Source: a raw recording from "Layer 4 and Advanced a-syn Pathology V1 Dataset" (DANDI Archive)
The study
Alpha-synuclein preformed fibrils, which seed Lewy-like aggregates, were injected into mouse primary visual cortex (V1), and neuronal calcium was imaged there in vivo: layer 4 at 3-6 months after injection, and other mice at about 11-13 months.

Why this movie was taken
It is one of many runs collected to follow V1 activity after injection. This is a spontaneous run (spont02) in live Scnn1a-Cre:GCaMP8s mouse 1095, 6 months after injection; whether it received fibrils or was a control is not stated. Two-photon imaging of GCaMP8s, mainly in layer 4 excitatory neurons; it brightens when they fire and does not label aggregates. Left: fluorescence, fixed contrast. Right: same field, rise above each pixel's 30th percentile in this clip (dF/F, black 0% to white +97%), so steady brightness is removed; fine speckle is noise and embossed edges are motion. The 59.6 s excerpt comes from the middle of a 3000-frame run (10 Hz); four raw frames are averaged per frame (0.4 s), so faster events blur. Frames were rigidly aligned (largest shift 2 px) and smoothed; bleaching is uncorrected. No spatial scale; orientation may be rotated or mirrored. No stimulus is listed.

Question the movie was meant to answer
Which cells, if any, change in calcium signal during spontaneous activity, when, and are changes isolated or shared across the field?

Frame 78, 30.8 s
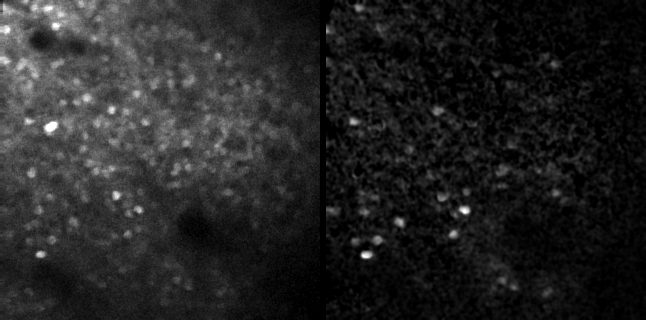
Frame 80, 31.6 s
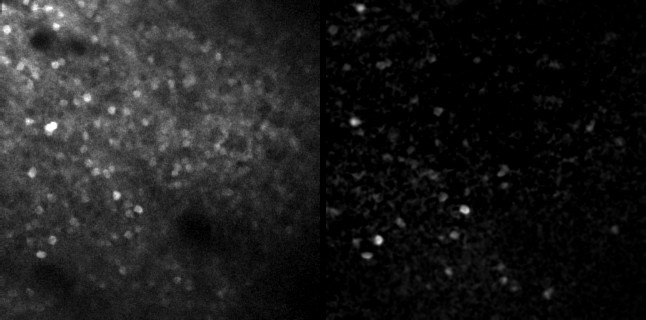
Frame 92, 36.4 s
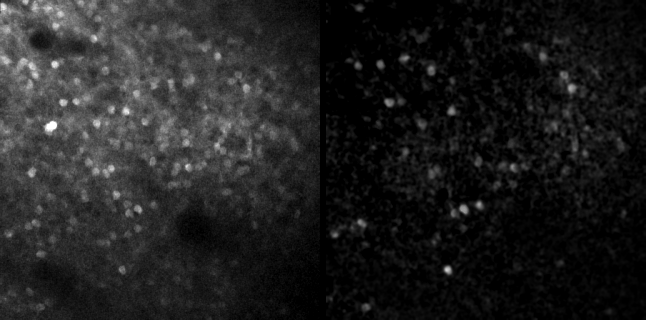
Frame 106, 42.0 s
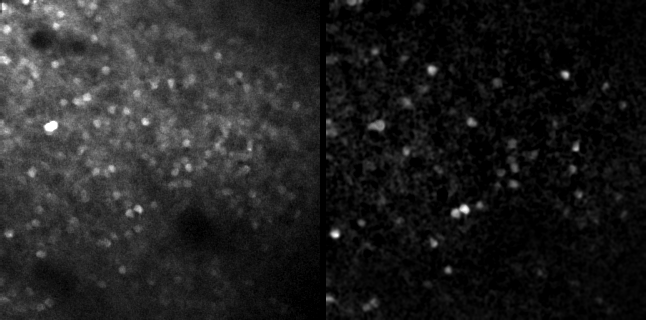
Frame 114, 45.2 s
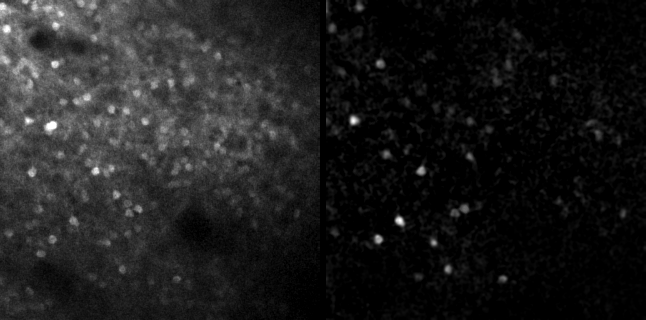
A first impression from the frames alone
The same three scattered neurons appear together in two episodes about 14 s apart. Seen: the brightest soma's neighbour and the leader's neighbour are both raised at 30.8-32.0 s. The third soma is raised at 30.8 s and peaks at 33.2 s. All three are strong again at 45.2-45.6 s, and all are still detectable at 47.6 s. The notes treat these as separate events. Inference: this could be a small ensemble reused by shared input. It could also be a set of cells lying slightly off the usual focal plane and revealed together by depth shifts, because the first episode begins during a focus disturbance and the second leads into one. The leader's neighbour is strong alone at 52-57 s, so one depth change does not explain all its activity. The three were picked after viewing, so chance is also possible.

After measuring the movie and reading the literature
Three neurons brighten together twice; grouping unproven
Three nerve cells in mouse visual cortex brighten together in two periods about 14 seconds apart, but hundreds of equally good trios appear when cell timings are shuffled, so one minute of film cannot show that they form a special group.

The needed test could not be run: fixing these three cells and testing them in the other 2400 raw frames, with depth known. Nothing below replaces it.

Seen. Three of 297 measured somata brighten together in two periods, about 30.8-34 s and 44.8-48 s, with 14 joint frames of 150. The signals are soma-shaped, of similar width in both periods, and the surrounding ring stays flat. The cells do not act as a unit. In the first period A and B switch on at frame 78, while C was up from 75, dips, and peaks at 84. In the second, A and C lead and B peaks 1.6-2 s later. A and C also overlap at 15.2-16 s without B. Ten cells, not three, are active in both periods.

Could chance do it? Readily. About 150 active cells make 551,300 trios. With every cell's timing shifted independently, each of 20 shuffles holds 386-671 trios as good as this one. The real clip holds 1369, and shifts of at most 6 s, which keep slow shared changes, give 683-822. So chance and slow shared change account for perhaps half of such trios, and an excess remains. That counts against a pure-chance account. The trio alone, uncorrected for being picked, has p=0.016, or p=0.0005 after slow baselines are removed; there, real trios of that size number 15 against 0-6 in full shuffles but 1-25 in limited ones. By pairs only A-C is correlated (0.59); B-C is 0.10. The excess is a property of the population and does not identify these three.

Could focus do it? As a whole cause, unlikely, but it is not excluded. Jitter and a change among 89 inactive cells accompany the first period, a smaller one falls at frame 109 as A and C begin to rise, and 57% of B's variance follows slow components of inactive cells. Against this, none of A's seven neighbours rises and inactive cells are not unusual in the joint frames. Without frames 76-98 the trio's overlap has p=0.07.

Untested: cause, shared input, and any effect of fibrils, since treatment is unknown. The trio could not be followed in any of four other movies.

Literature. The nearest paper opened, PMC8376248, already shows recurring spontaneous ensembles in visual cortex layer 2/3 by a similar shift test. Only the layer and preparation would be new.

Verdict (inference): co-brightening confirmed with corrections; its meaning cannot be told. Chance overlap with shared slow change about 60%, a real small group 25%, focus 10%, other causes 5%.

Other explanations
1. Small ensemble or shared input (this trio, or pair A-C): about 25%. For: the excess of real trios, the trio's uncorrected p values, and A-C r=0.59, p=0.02 (0.64, p=0.007 after removing drift components; pair chosen after the fact), and A-C overlap at 15 s. Against: B-C r=0.10; B is on in frames 128-150 with C silent and A weakly on at four frames; onset order changes.
2. Focus or depth shift as the whole cause: about 10%. No z-stack, so it cannot be tested directly. For: 0.3-0.5 px jitter at frames 77-85 and a raised step in 89 inactive ROIs at frames 78-82 (0.86-0.92); also a step of 0.86 at frame 109, as A and C first rise in episode 2 (90th percentile 0.84); inactive-ROI component 2 is higher in both episodes than before them, and drift components explain 57% of B's variance (active-cell 95th percentile 66%); the leader looks squashed at frames 78-80. Against: in frames 111-121 the step is ordinary (0.67-0.80); no component of the inactive ROIs is unusual in the joint frames (p 0.16-0.79); 7 of 7 neighbours of A do not rise; soma width is similar in the episodes; drift explains only 15% of A and 14% of C. Dropping frames 76-98 leaves 9 joint frames against 2.0 expected, p=0.07, so the association without episode 1 is not significant.
3. Neuropil bleed-through: <5%. Ring traces stay near zero; corrected and displayed traces agree, r=0.98-0.99.
4. Alpha-synuclein effect: untestable, treatment unknown.

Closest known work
Nearest: PMC8376248 (passages opened), recurring ensembles in spontaneous activity of mouse visual cortex layer 2/3, with pairwise coactivity tested against 1000 circular shifts. Same: area, method, recurrence, kind of null. Differs: layer 2/3, weeks of sessions, ensembles found by algorithm over all cells; shuffled data still gave 0.8 stable ensembles against 2.8 real. Left as new here: only layer 4 and this preparation, and not demonstrated.
PMC8643497 (passages opened): fibrils injected in striatum, layer 2/3 somatosensory cortex; pairwise correlation raised during whisking, not stationary epochs. No recurring trio.
PMC7318612 (passages opened): depth motion alters calcium signals, though somata change relatively little for a few microns.
PMC3805944 (search result only, not opened): multiple testing of synchronous patterns.

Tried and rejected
Corrected on review: my counts in checks (real 451, 763, 580; shuffles 81-157, 190-283, 102-260) used rules stricter than the trio itself meets, because its second run is only 3 frames; a check uses its own size. Removing four drift components left zero trios in real and shifted data, so it is uninformative. Matching to the 5-month field failed. The brightest soma's trace is display-saturated and unusable. The two windows share 2.2 times the expected cells, but 12% of window pairs at that lag do as well. Neighbouring ROIs counted twice do not explain the excess.
Processing: four-frame averaging (0.4 s) can merge separate events and hide onset order below 0.4 s but cannot create multi-second soma signals. The 30th-percentile display baseline did not create them, since they are in the left panel. The excerpt (600 of 3000 raw frames) greatly limits the test, and rigid alignment leaves depth and subpixel motion.

